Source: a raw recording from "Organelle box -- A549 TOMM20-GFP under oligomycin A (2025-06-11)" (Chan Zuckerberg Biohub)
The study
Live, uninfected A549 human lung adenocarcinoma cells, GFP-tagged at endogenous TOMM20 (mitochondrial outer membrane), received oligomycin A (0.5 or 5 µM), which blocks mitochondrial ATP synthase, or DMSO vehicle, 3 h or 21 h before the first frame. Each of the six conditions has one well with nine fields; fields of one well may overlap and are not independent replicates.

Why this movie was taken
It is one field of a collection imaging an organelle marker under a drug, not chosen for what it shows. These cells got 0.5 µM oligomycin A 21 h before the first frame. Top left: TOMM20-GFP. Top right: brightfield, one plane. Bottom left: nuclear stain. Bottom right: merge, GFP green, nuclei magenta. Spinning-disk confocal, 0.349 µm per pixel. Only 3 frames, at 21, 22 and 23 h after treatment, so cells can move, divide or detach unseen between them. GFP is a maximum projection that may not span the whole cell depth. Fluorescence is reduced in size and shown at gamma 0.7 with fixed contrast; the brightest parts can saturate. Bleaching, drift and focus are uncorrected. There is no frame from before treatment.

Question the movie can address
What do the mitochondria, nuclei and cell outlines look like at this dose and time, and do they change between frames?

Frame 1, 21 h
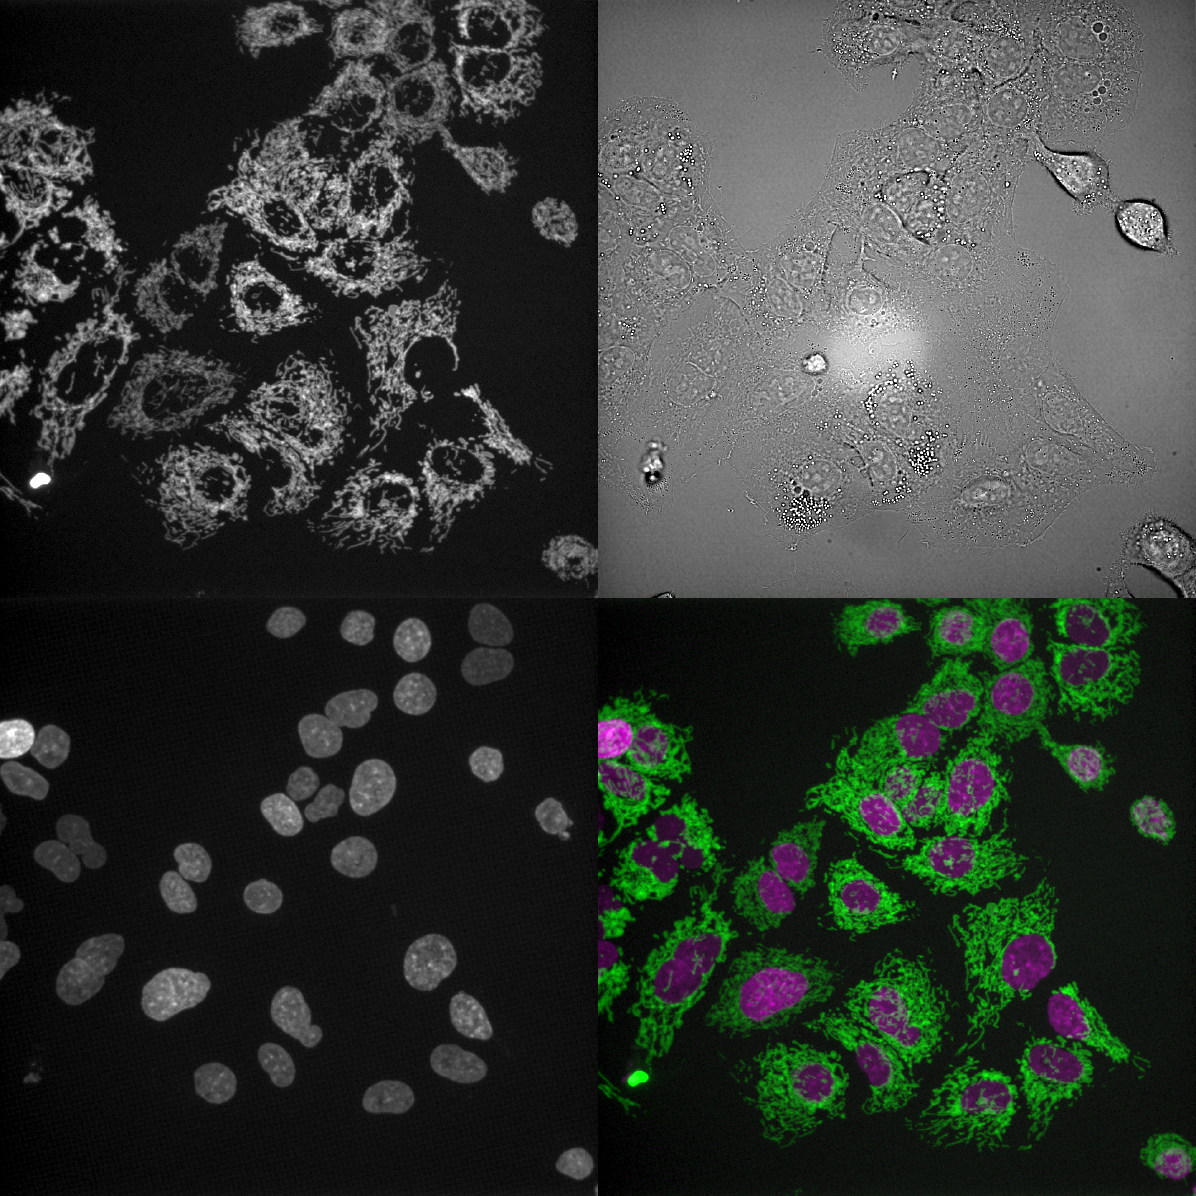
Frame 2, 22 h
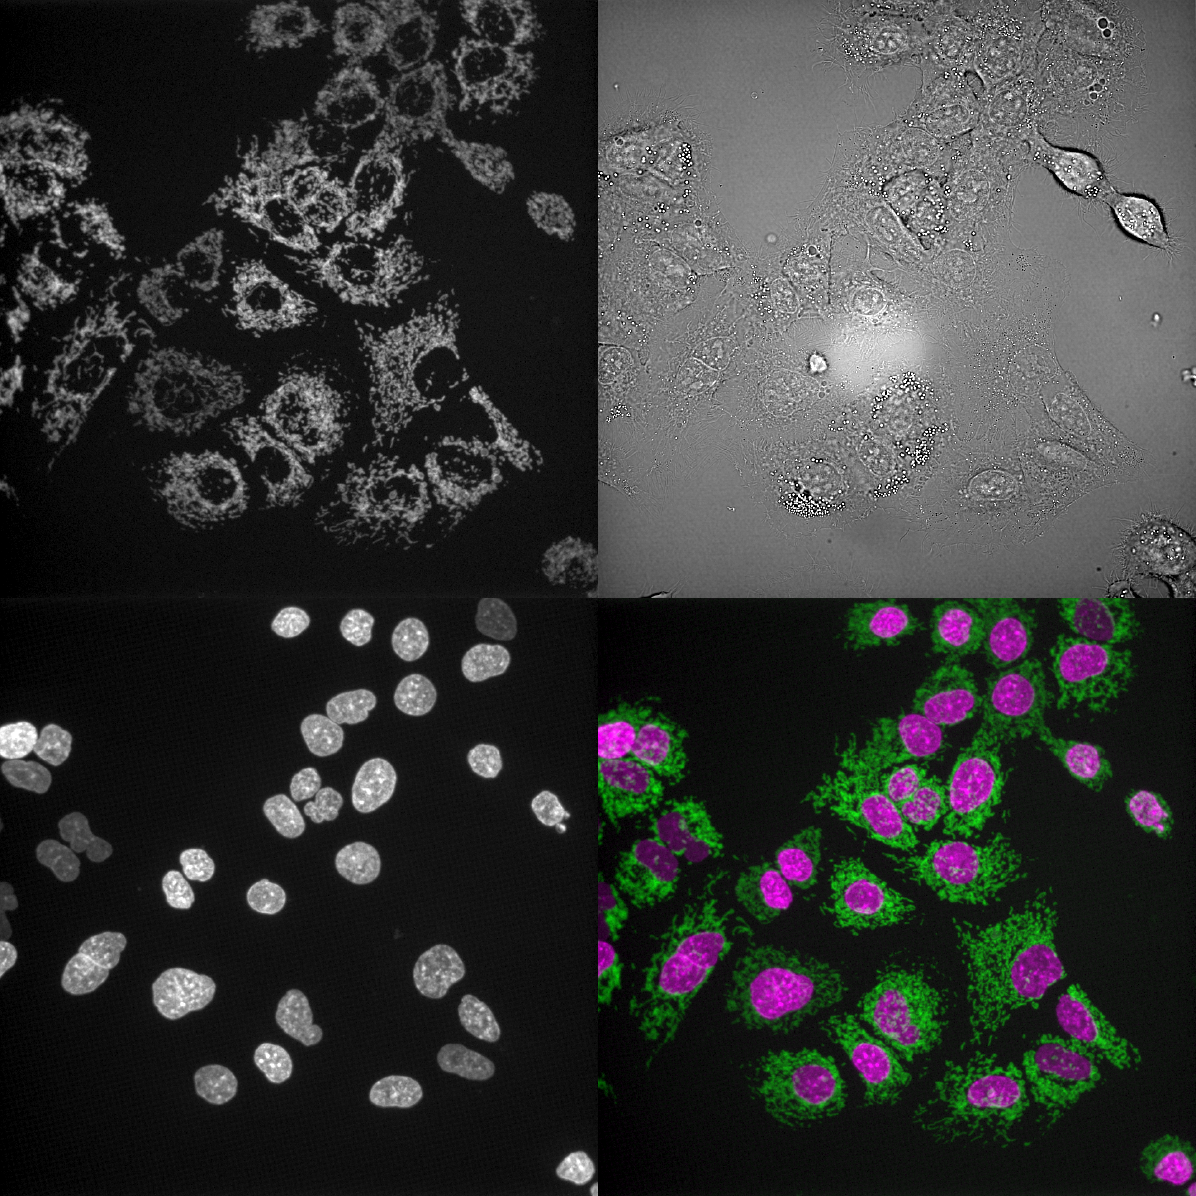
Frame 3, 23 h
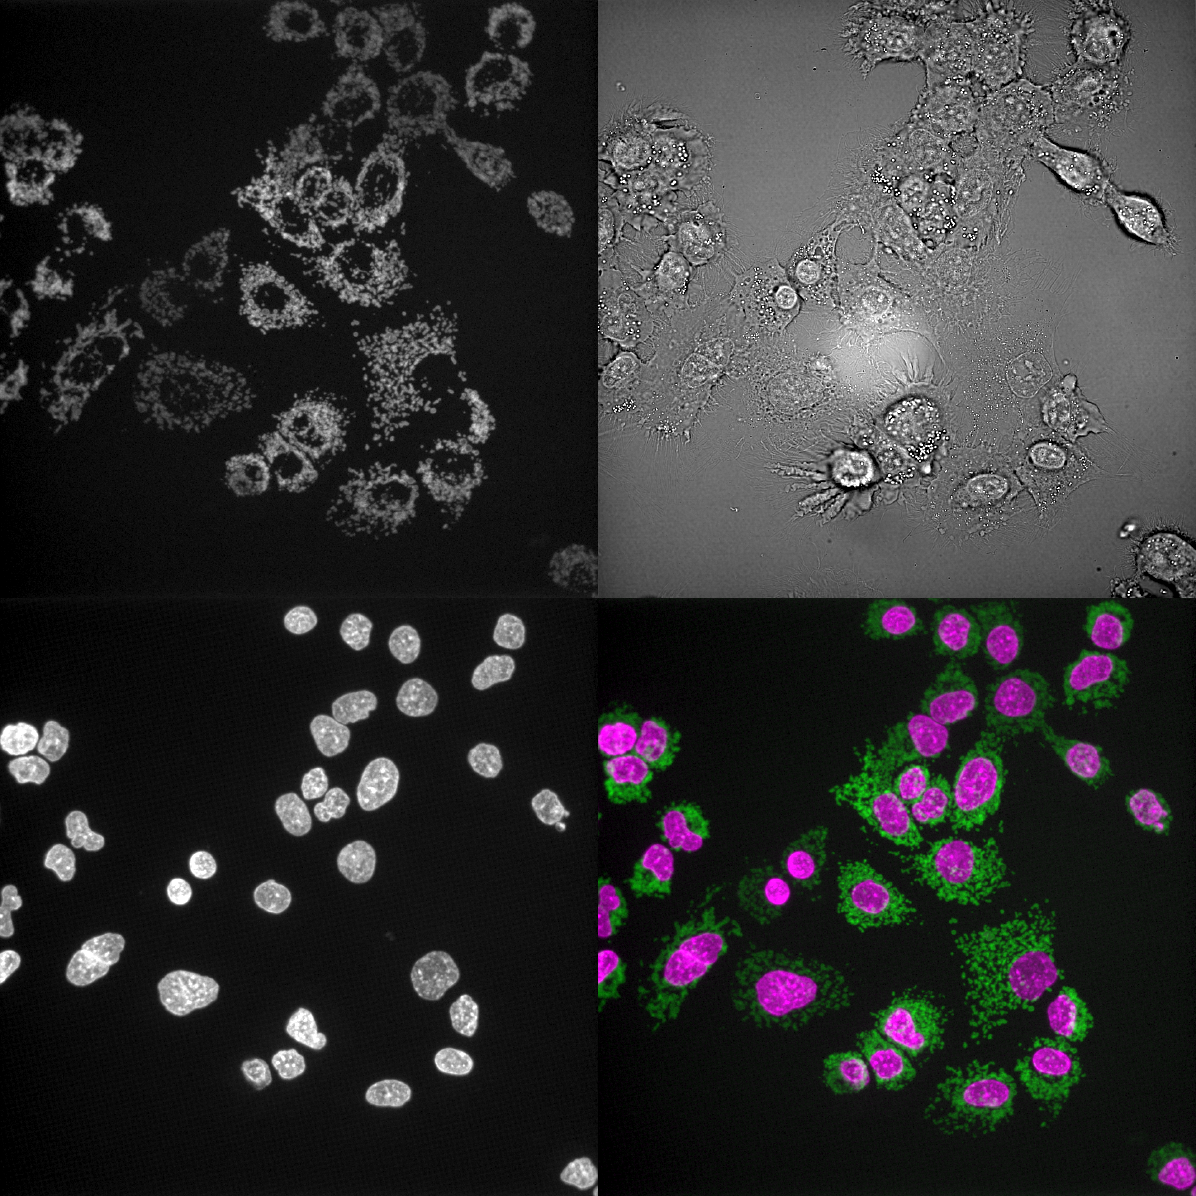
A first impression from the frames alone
Two adjacent nuclei condense together while the surrounding cytoplasm stays spread. Frames: both nuclei are ordinary ovals at 21 h, slightly smaller and clearly brighter at 22 h, and by 23 h the smallest, roundest and most intensely stained in the field. In brightfield they become smooth, sharply outlined discs. They stay unfragmented, and the cytoplasm around them is still spread with weak TOMM20, although other cells retract while their nuclei condense less. Knowledge: classic apoptosis usually brings rounding, blebbing and nuclear fragmentation; whole-nucleus shrinkage without rounding fits necrotic pyknosis better. Inference: the timing could reflect sister cells with shared vulnerability, cytoplasm shared through a bridge, or one binucleate cell, which hourly frames cannot separate.

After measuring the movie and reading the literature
Two touching nuclei shrink together under stress
In lung cancer cells given a drug that blocks mitochondrial energy production, two touching cells both shrank and rounded their nuclei to about half the visible area over two hours, but nuclei across the field were shrinking too, and in most comparable neighbouring pairs only one nucleus shrank this far.

The tests that would decide this, lineage, nuclear height, membrane integrity, caspase activity and an unilluminated control, cannot be run here. What can be counted is modest: of 28 touching pairs in six fields, both nuclei fell below 0.6 of their starting area in two. In seven others only one did.

The reported pair is nevertheless real. From 21 to 23 h its nuclei fall to 0.47 and 0.54 of starting area, become nearly circular, and look like smooth discs in brightfield with no visible fragments. At 22 h both stand at 0.79, when the field median is 0.95. Separate outlines and mitochondrial territories indicate two cells, though a fine bridge would escape notice.

The description needs three corrections. Early brightening is not condensation: integrated stain roughly doubles across the field, and in that hour it is unrelated to area change. In the second hour shrinking nuclei do brighten more than stable ones (1.24 vs 0.99), so some concentration or added uptake then is likely, but saturation limits the measurement. The cytoplasm is not spared; its mitochondrial territory contracts like the field's (0.70 and 0.75 vs 0.74). And loss of volume is unproven: flat nuclei 4-5 um tall that round into spheres would give the same loss of area.

The pair belongs to a wider change. Median nuclear area falls to 0.76-0.83 in all five oligomycin fields opened and to 0.92 in the single DMSO field. A second mirror-like pair, in another well after 3-5 h of drug, reaches 0.51 and 0.53.

Touching nuclei change more alike than chance when fields are pooled (p=0.001). This is clear in only two fields of one well, runs the other way at 5 uM, and reaches only p=0.051 without field_0_2_001001. A smooth trend with position removes it (r=0.08, p=0.25); the first-hour residual (0.30, p=0.009) falls to 0.13 (p=0.11) without the reported pair. I therefore infer similar injury in two neighbours, from shared position or lineage; neither is shown, and drug, light and dye remain mixed as causes. Necrotic pyknosis, early apoptosis and sublethal compaction all remain open.

The record has no analysis of this. Nearest in print, A549 sisters under yessotoxin tend to share death modality (PMC6039982); correlated sister death times are also established (PMC6299096). What remains new is one illustrated pair under oligomycin, plus a second like it, which is of low interest.

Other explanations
1. Local position or microenvironment, no kinship (about 0.45). For: similarity fades with distance (0.57 below 50 px, 0.23 at 50-75, 0.09 at 75-110) and a linear trend removes it. Against: first-hour residual, which depends on this pair.
2. Sister cells sharing vulnerability (about 0.3). For: touching, similar starting area, stain and low TOMM20. Against: no division filmed; 7 of 9 extreme touching pairs are discordant, though touching cells need not be sisters.
3. Coincidence of two strong shrinkers (about 0.18). For: only 2 of 28 pairs. Against: main-field similarity p=0.006, although this includes the pair chosen for being similar.
4. Shared cytoplasm, or one binucleate cell (about 0.07). Against: separate outlines and TOMM20 territories.
Mode, a separate question: sublethal rounding or compaction about 0.45, necrotic pyknosis about 0.3, early apoptosis about 0.25; untested. Absence of fragments does not exclude early apoptosis.
Processing: the area is two-dimensional, so rounding in depth can mimic shrinkage. Stain uptake or exposure explains most of the 21-22 h brightening. Saturation limits 23 h intensity. Focus shift may sharpen discs at 23 h, but cannot readily halve two nuclei while neighbours (262,298) and (354,258) stay at 0.91 and 0.85. The source does not say how the nuclear channel was projected. GFP projection may hide cytoplasm outside its depth.

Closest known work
Nearest: PMC6039982 (opened, passages), A549 cells under yessotoxin: sister cells tend to die by a similar modality, apoptotic-like or necrotic-like. Same: cell line, similar fates in cell pairs; differs: toxin, long tracking, known kinship.
PMC6299096 (opened, passages), HCT116 under cisplatin: sister apoptosis times correlate (rho about 0.64, 93 pairs), while unrelated cells at similar distance share fate less. Differs: proximity was excluded there and cannot be here.
PMC6303304 (opened, passages): sister time-to-death strongly correlated under vincristine in leukaemia cells.
PMC3694102, PMC4635527 (not opened; abstracts): chromatin compaction on ATP depletion or ischaemia, reversible.
PMC3877549 (opened, passages): oxidative necrosis with ATP depletion, rounding and only partial chromatin condensation.
PMC11468280, PMC11567556 (both opened, passages): dye toxicity and phototoxicity as confounders.
Left as new: only one paired instance under oligomycin with a TOMM20 marker, and one similar pair in another well; no new principle.

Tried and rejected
Adaptive-threshold areas were replaced by half-maximum areas, because brightening inflates outlines (the pair would end at 701 and 787 px). Split or merged tracks, including (457,465), were removed. Low TOMM20 and initial stain load as predictors: no significant relation in any of six fields. First pooled pair test included the overlap strip (29 pairs, p=0.002); repeated without it (28 pairs, p=0.001). Mutual-nearest pairs in 5 uM did not match (0.202 vs 0.188). Overlap: only main and field_0_2_000000 clearly shared. A gallery site in other3 was on empty background and carries no evidence. Dose was not compared: too few fields. DMSO rests on one field and two touching pairs, so it cannot show that pairing is absent there.

